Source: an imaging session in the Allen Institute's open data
# A motor cortex neuron that fires when the reward is already arriving

A thirsty mouse had one neuron in its motor cortex coupled to a water spout. The brighter the neuron's calcium signal, the faster the spout came. The mouse earned water on 73 of 74 trials, the trials grew shorter, and for a time the neuron's response at the end of each trial roughly doubled. This looks like an animal learning to command a single cell.

The details suggest otherwise. The neuron stayed nearly silent for most of each approach, and its resting fluorescence, helped by measurement noise, pulled the spout in regardless. It burst when the mouse licked, whether or not anything could be gained. For the last seven trials the link between cell and spout froze, and the cell carried on as before.

The session therefore shows what a patch of motor cortex does when reward asks almost nothing of it. The circuit's activity still changed. It gathered around the moment the spout arrived, and one cell with no direct hold on the spout more than tripled its response within a few trials, perhaps in one.

## The circuit and the task

The cells lay 150 µm deep in primary motor cortex, in upper layer 2/3. Neurons here combine input from sensory cortex, thalamus and one another, and pass it to the deeper layers that send commands toward the muscles. Tying reward to one of them, the conditioned neuron, tests whether the brain can find and adjust a single cell.

The published version of this task gives the expected answer (Daie and colleagues, bioRxiv preprint, 2026). Mice raise the conditioned neuron's activity within tens of trials, chiefly at the end of each trial, while most surrounding cells change little. Brief bursts produce most of the spout's movement in the last second before reward.

The animal here was a five-month-old male, four days into water restriction. Its earlier training is not recorded. It carried a Cas9 transgene, but the records name no gene edit, calcium indicator or labelled cell type. Twenty hand-picked cells gave usable two-photon signals, at 58 frames per second, through about 100 seconds before the task and 14 minutes of it. Response sizes below are percentage changes in brightness, an indirect measure of firing.

Each trial began with a tone. The spout then had ten seconds to travel 7 mm, at a speed set by how far the conditioned neuron's brightness exceeded a threshold. Once it arrived, a lick released water. The mouse licked early from the first trial, typically making contact 0.54 s before arrival, with about 1 mm still to go. After the water, the spout stayed in reach for at least three seconds, and withdrew for the next trial only once the neuron's signal had been low for 0.2 s.

## 1. Resting glow and noise did most of the work

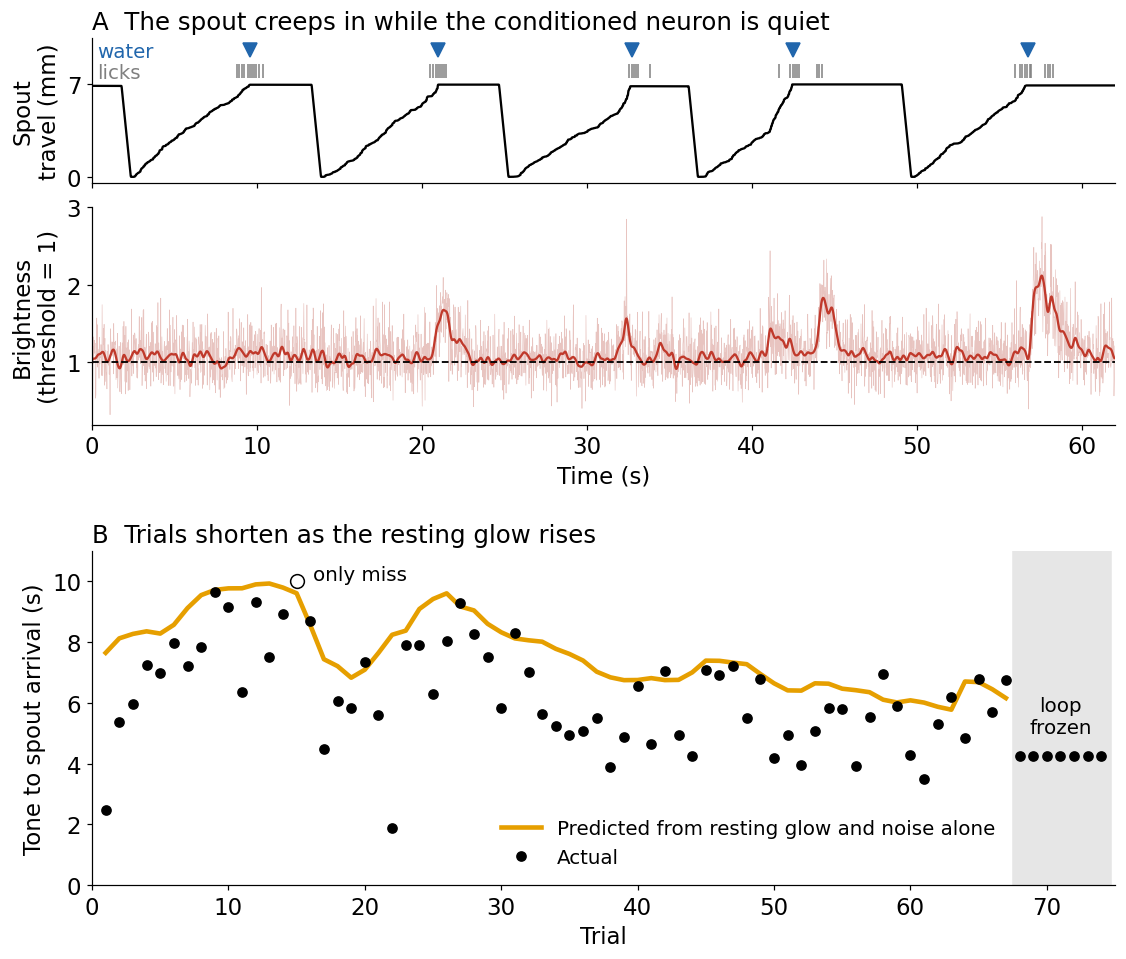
The threshold was low, 14% beneath the neuron's median brightness before the task, whereas the published task sets it at that median. The cell then dimmed, and early in the task it rested about 4% above threshold. Its signal also flickered from frame to frame by about 23%, probably mostly photon noise. Upward flickers advanced the spout and downward ones could not pull it back, so the spout crept in steadily while the cell was quiet (panel A).

Resting glow and noise account for about 81% of the spout's travel, in roughly equal parts. A simulated cell with the same glow and noise but no bursts would have succeeded on about 63 of the 67 trials in which the link worked. It would have needed 7.7 s on average, against the real 6.3 s. The last second of a typical trial supplied only 23% of the distance, unlike the final rush seen in the published task.

The neuron placed its activity no better than chance. Replayed at random shifts in time under the same rules, its signal would have brought the spout in just as soon, in 6.1 s (95% of shifts gave 5.9 to 6.4 s). In the two seconds after the tone, the cell stood about 1% above its resting level, both early and late in the session.

## 2. A slow brightening can explain much of the speed-up

The approach shortened from 7.2 s in the first twenty trials to 5.5 s in trials 44 to 63, after which the experimenter slightly lowered the gain. Between these early and late periods the neuron's resting brightness rose by about 6%. Because the cell sat so close to threshold, that small rise had a large effect. The burst-free simulation sped up from 8.7 to 6.6 s, the same proportion as the real trials (panel B).

A more cautious estimate removes the brightening but leaves every burst at its recorded time. It credits the brightening with about half of the improvement. That probably understates it, since a slower spout would also have delayed the licks and their bursts.

The brightening was not special to the conditioned neuron. Across all cells, resting levels changed by a median of +6%, ranging from −8% to +17%, while the tissue slid about 2 µm sideways. The microscope tracked the slide, but only in 2 µm steps, and one step changed the conditioned neuron's brightness by about 4%. A slight misalignment or change of focus could therefore suffice, though a rise in steady firing would look similar. Either way, shorter trials are weak evidence that this mouse learned to control this cell.

## 3. The conditioned neuron bursts with licking

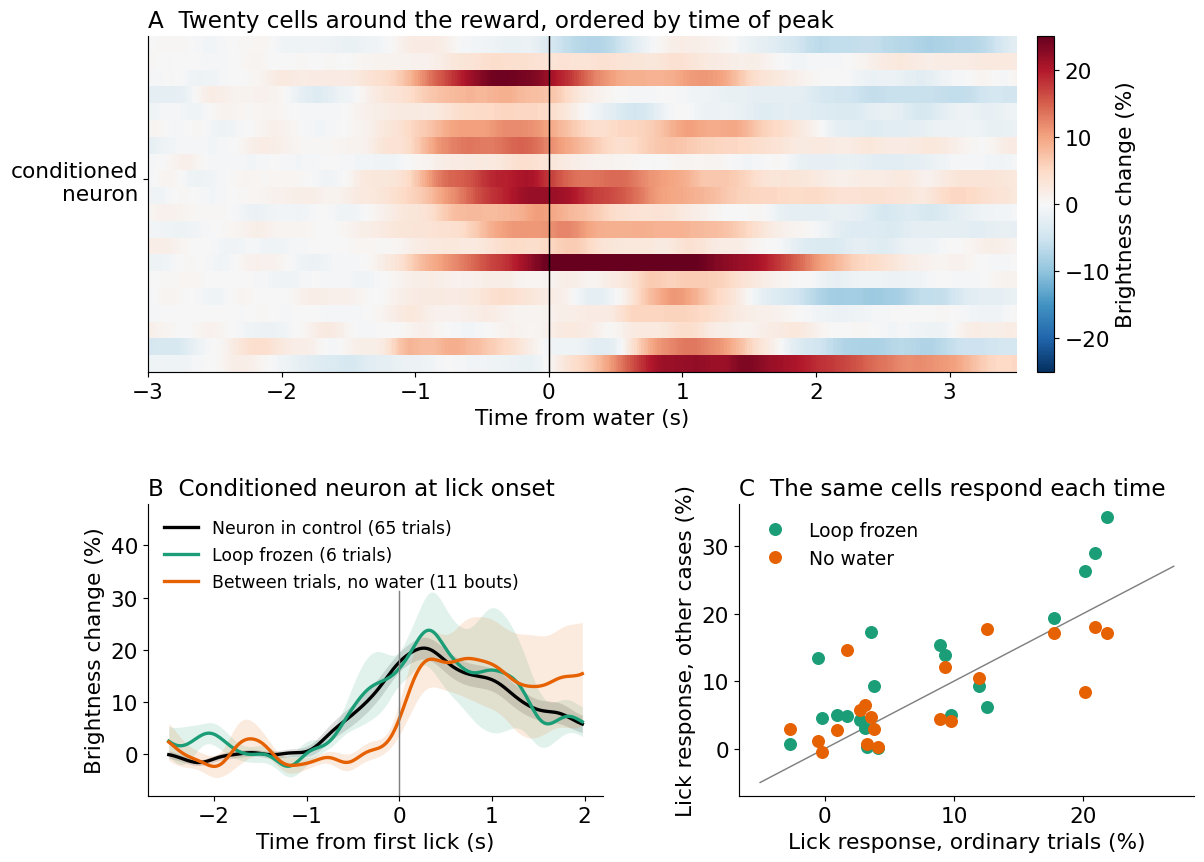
The neuron produced 69 bursts, counting rises of at least 30%. The typical one reached 52% and lasted 0.8 s at half height. Their rate, 5.0 per minute, was close to the 4.7 per minute seen before the task.

Sixty-two of the 69 peaked within half a second of a lick, where chance would place about 21. Only six fell between the tone and the last second of the approach, although that stretch filled 46% of the session. Forty peaked after the trial had ended, when they could only delay the next one. Even then, with the spout parked in reach, about 95% came with licking, against 43% by chance.

A conditioned neuron will always tend to look active just before reward, because its activity is what ends the trial. This bias alone would produce a 10% rise in the final second, against the 16% observed. Two situations escape it (panel B).

The first is the frozen link. From trial 68, for reasons the records do not give, the control signal stuck at one value and the spout arrived in 4.3 s whatever the cell did. Six of these trials were imaged to the end, and the neuron brightened at lick onset in at least five. The rise averaged 19%, compared with 18% when it was in control. The mouse may not have noticed the change, so a learned habit could also have persisted this way.

The second is licking between trials. In eleven bouts that brought no new water, ten of them at an essentially stationary spout, the neuron brightened by 17% on average. Its response therefore needs neither an approaching spout nor a reward. The pattern across all twenty cells also resembled that of ordinary trials, with correlations of about 0.8 for frozen trials and 0.7 for dry bouts (panel C).

The only miss fits this picture. On trial 15 the spout ran out of time at 95% of its journey, with the mouse already licking. The neuron then gave its largest burst of the task so far, peaking 0.9 s too late. It burst about ten times in the next half-minute, amid extra licking, roughly as often as in the whole previous three minutes.

The neuron probably receives input related to reaching for the spout, whether from the tongue, the jaw or an accompanying shift of posture. On ordinary trials it was halfway to its peak 0.3 s before the first contact. In dry bouts it had no such lead, so the early rise may reflect licks that fell short of the spout. Because a burst also speeds the spout, this could form a small positive feedback loop: the spout comes near, the mouse reaches, the cell fires, and the spout covers the last stretch faster.

## 4. The circuit marks the tone briefly and the spout's arrival strongly

Six of the twenty cells followed the tone with a blip of about 7% that peaked after 0.1 s, though the spout's withdrawal, ending just before, may have contributed. The conditioned neuron was not among them. As a group they showed no reliable adaptation, although one cell's response faded from 10% to 2%.

The circuit then stayed fairly quiet until the spout drew close. The neighbours' average activity followed the spout's position better than the time since the tone. Around arrival, 13 cells brightened beyond chance and none dimmed (panel A above). The four strongest, including the conditioned neuron, rose by 17 to 22%.

A second wave followed, with five cells peaking between about 0.8 and 1.4 s after the water. Its strongest member ignored the arrival on average, then climbed by 25% and stayed above half height from 0.5 to 2.8 s after the water. It rose on 62 of 71 rewarded trials. It resembles a reward detector, yet it also rose after the missed trial and after dry licking. It more likely follows some later part of the act, such as the mouth movements that end a bout.

This cell and one other were unusual in wandering up and down almost continuously. Their events lasted about 1.5 and 2 s, against 0.6 s in the sharpest cells. Steadily firing inhibitory neurons could give such signals, but that identity is a guess.

Licking does move the brain, and every cell's signal includes light from surrounding fibres. Neither seems to explain the large responses. Six weakly responding cells, used as a background reference, rose by only 2% at arrival, and the conditioned neuron kept a 15% response after their signal was discounted. A sideways shift of the size that licking produced changed no cell's signal by more than about 8%. The smaller responses could still be background or movement, so 13 is a generous count.

## 5. The neuron already belonged to a group

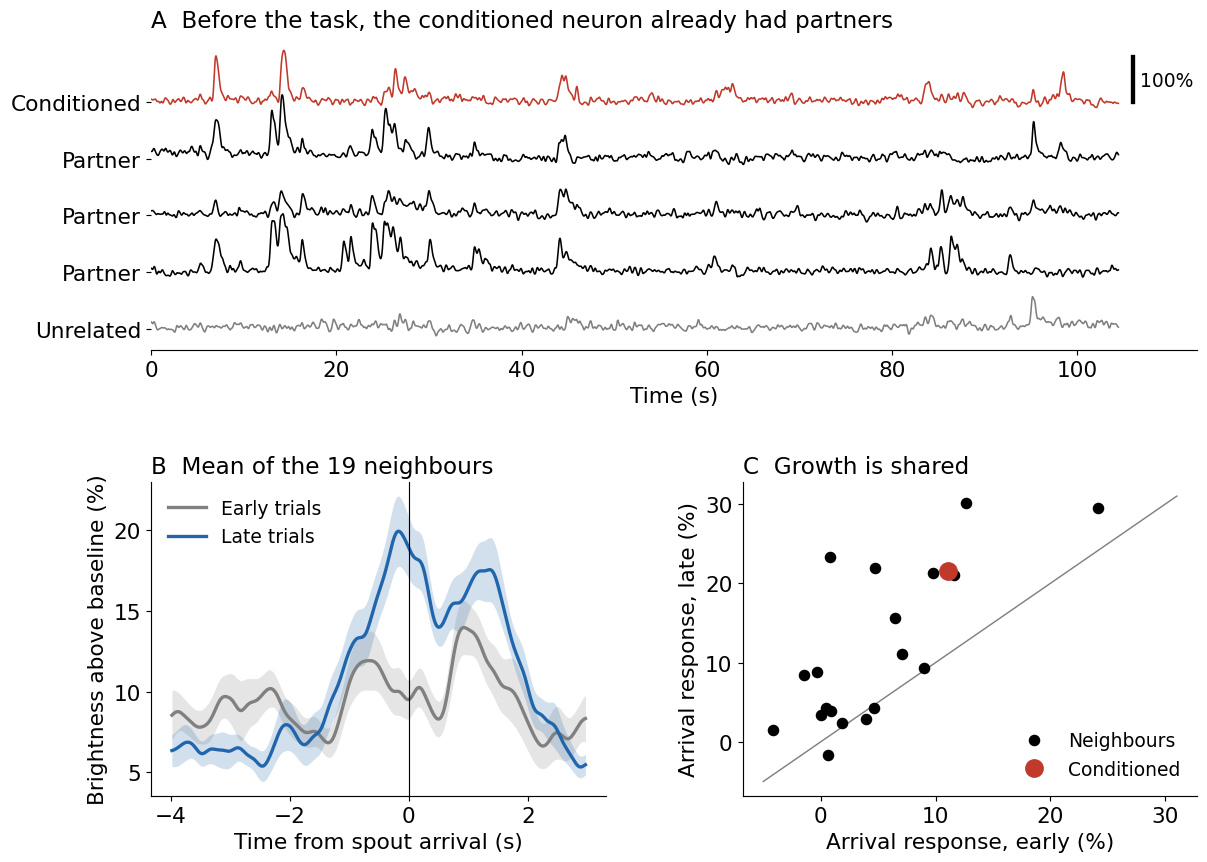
Large events were sparse. The median cell produced 3.2 per minute, two cells produced none, and the five busiest supplied half of all 984. For 63% of the session no cell was in a large event. Yet five or more were active at once for 3% of the time, about fifty times what independent cells would give. Allowing for their shared timing within the trial leaves a roughly sevenfold excess.

The conditioned neuron had partners before the task began (panel A). Three cells followed it with correlations of about 0.6, against a median of 0.3 for its neighbours. The ranking of its nineteen neighbours, from closest to least related, carried into the task with a rank correlation of 0.84. Its closest partner was active during 55% of its bursts, where chance would give 14%. The sizes of their arrival responses also rose and fell together from trial to trial, with a correlation of about 0.7.

These partners appear to be separate cells. They had events of their own, and their frame-to-frame noise was essentially independent of the conditioned neuron's. Shared input, perhaps tied to the same movements, or local excitatory connections could bind them. Photostimulation in the published study showed that more correlated cells in this layer tend to excite each other more, although the relation was weak. Here, rewarding one neuron's burst usually meant rewarding a group that already existed.

## 6. Arrival responses grew across the group

The conditioned neuron's response at arrival, measured against the start of the trial, grew from 11% in the early period to 22% in the late one. This doubling depends on the trials compared: the first and second halves of the session gave 16% and 18%, with no reliable overall trend. Its neighbours, which had no direct effect on the spout, grew from 5% to 12% (p = 0.001), and sixteen of the nineteen increased (panels B and C above). Their growth held between halves too. The conditioned neuron ranked fifth of twenty in growth from early to late, and between fourth and tenth under other definitions of the response.

Just after the tone, the neighbours stood no higher above their resting level than before. Nor did the mouse lick more: it made 5.3 contacts around arrival in early trials and 5.0 in late ones. The background reference cells gained only two percentage points. However, part of the growth came at or just after arrival. Counting only the preceding second, when activity could earn something, the neighbours' increase was borderline and the conditioned neuron's unreliable.

Cells more closely tied to the conditioned neuron before the task tended to grow more, with a rank correlation of 0.52. Those cells were also the more active ones, and allowing for that left the relation uncertain.

This growth looks broader than the sparse change in the published work. But twenty chosen cells are no census, and conditioned neurons there typically ranked only at the 86th percentile, with wide scatter. One possibility is that reward strengthened the input to the whole group that fired just before it. Another is that the mouse developed a more vigorous reach that lick contacts do not reveal. Both would raise the conditioned neuron's response without the brain ever singling it out.

## 7. One neighbour's response jumped and stayed high

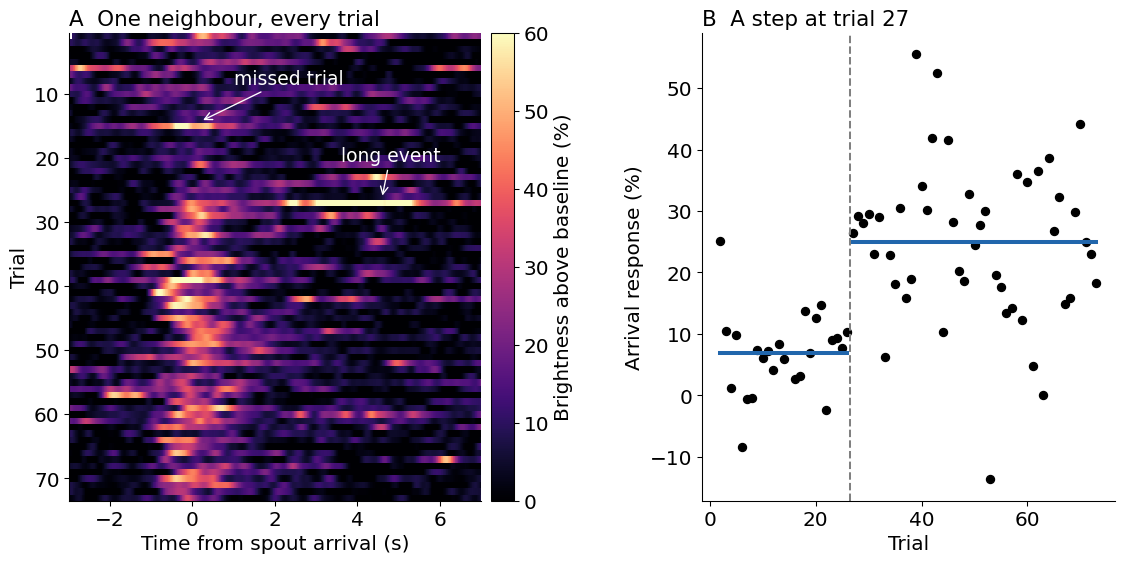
The sharpest change occurred in a cell that was not conditioned. Through trial 26 its response at arrival averaged 7% above its mid-approach level. From trial 27 onward it averaged 25%. It exceeded 15% on one of 24 rewarded trials before the switch and on 38 of 47 afterwards, and it kept the response to the end, eight minutes later. A step described the change better than a session-long climb, explaining 38% against 22% of the variation, although a rise spread over five trials fits about as well.

Across the ten trials on either side, this cell went from 8% to 23%, while the other cells together went from 5% to 6% and licking hardly changed. Its signal was the most closely tied to brain motion of any cell, but the step remained at moments with no detectable shift along the direction in which licking displaced the tissue. A change of focus is harder to exclude.

On trial 27 itself, the cell produced its largest event of the session. It nearly doubled in brightness and stayed high for several seconds, mostly after licking had stopped, while most other cells stayed near their usual level.

In the hippocampus, a prolonged dendritic calcium spike can give a neuron a new, lasting response in one trial by strengthening inputs active within seconds of it. This is called behavioural timescale synaptic plasticity (see "Bidirectional synaptic plasticity rapidly modifies hippocampal representations", eLife, 2021). A long, solitary event at the start of a lasting response is what that mechanism would predict.

Three observations argue for caution. The first enlarged response came about two seconds before the long event began, so that event cannot have started the change, though it might have secured it. The cell had already responded strongly on the missed trial, with no lasting effect. And four other cells showed less distinct steps on trials 22 to 25, around a spell of widespread bursting. The cell may have been pushed over its firing threshold by a wider change of state or posture. Plasticity within the cell is an attractive guess that this recording cannot confirm.

## What this session adds

In this one mouse, upper motor cortex held a sparsely active group of cells that fired together before the task and were recruited when the animal went for the spout. Within minutes their arrival response strengthened, in one cell abruptly, and the conditioned neuron gained no more than several of its neighbours.

A likely reason is that there was little to learn. Waiting brought water almost every time, and a lick-related cell was already active just before reward. Body movement and arousal were not measured, so new synaptic strength cannot be told apart from a new way of moving. The session does show that high success, shorter trials and a larger response in the conditioned neuron can all appear together with little sign of selective control over that cell.

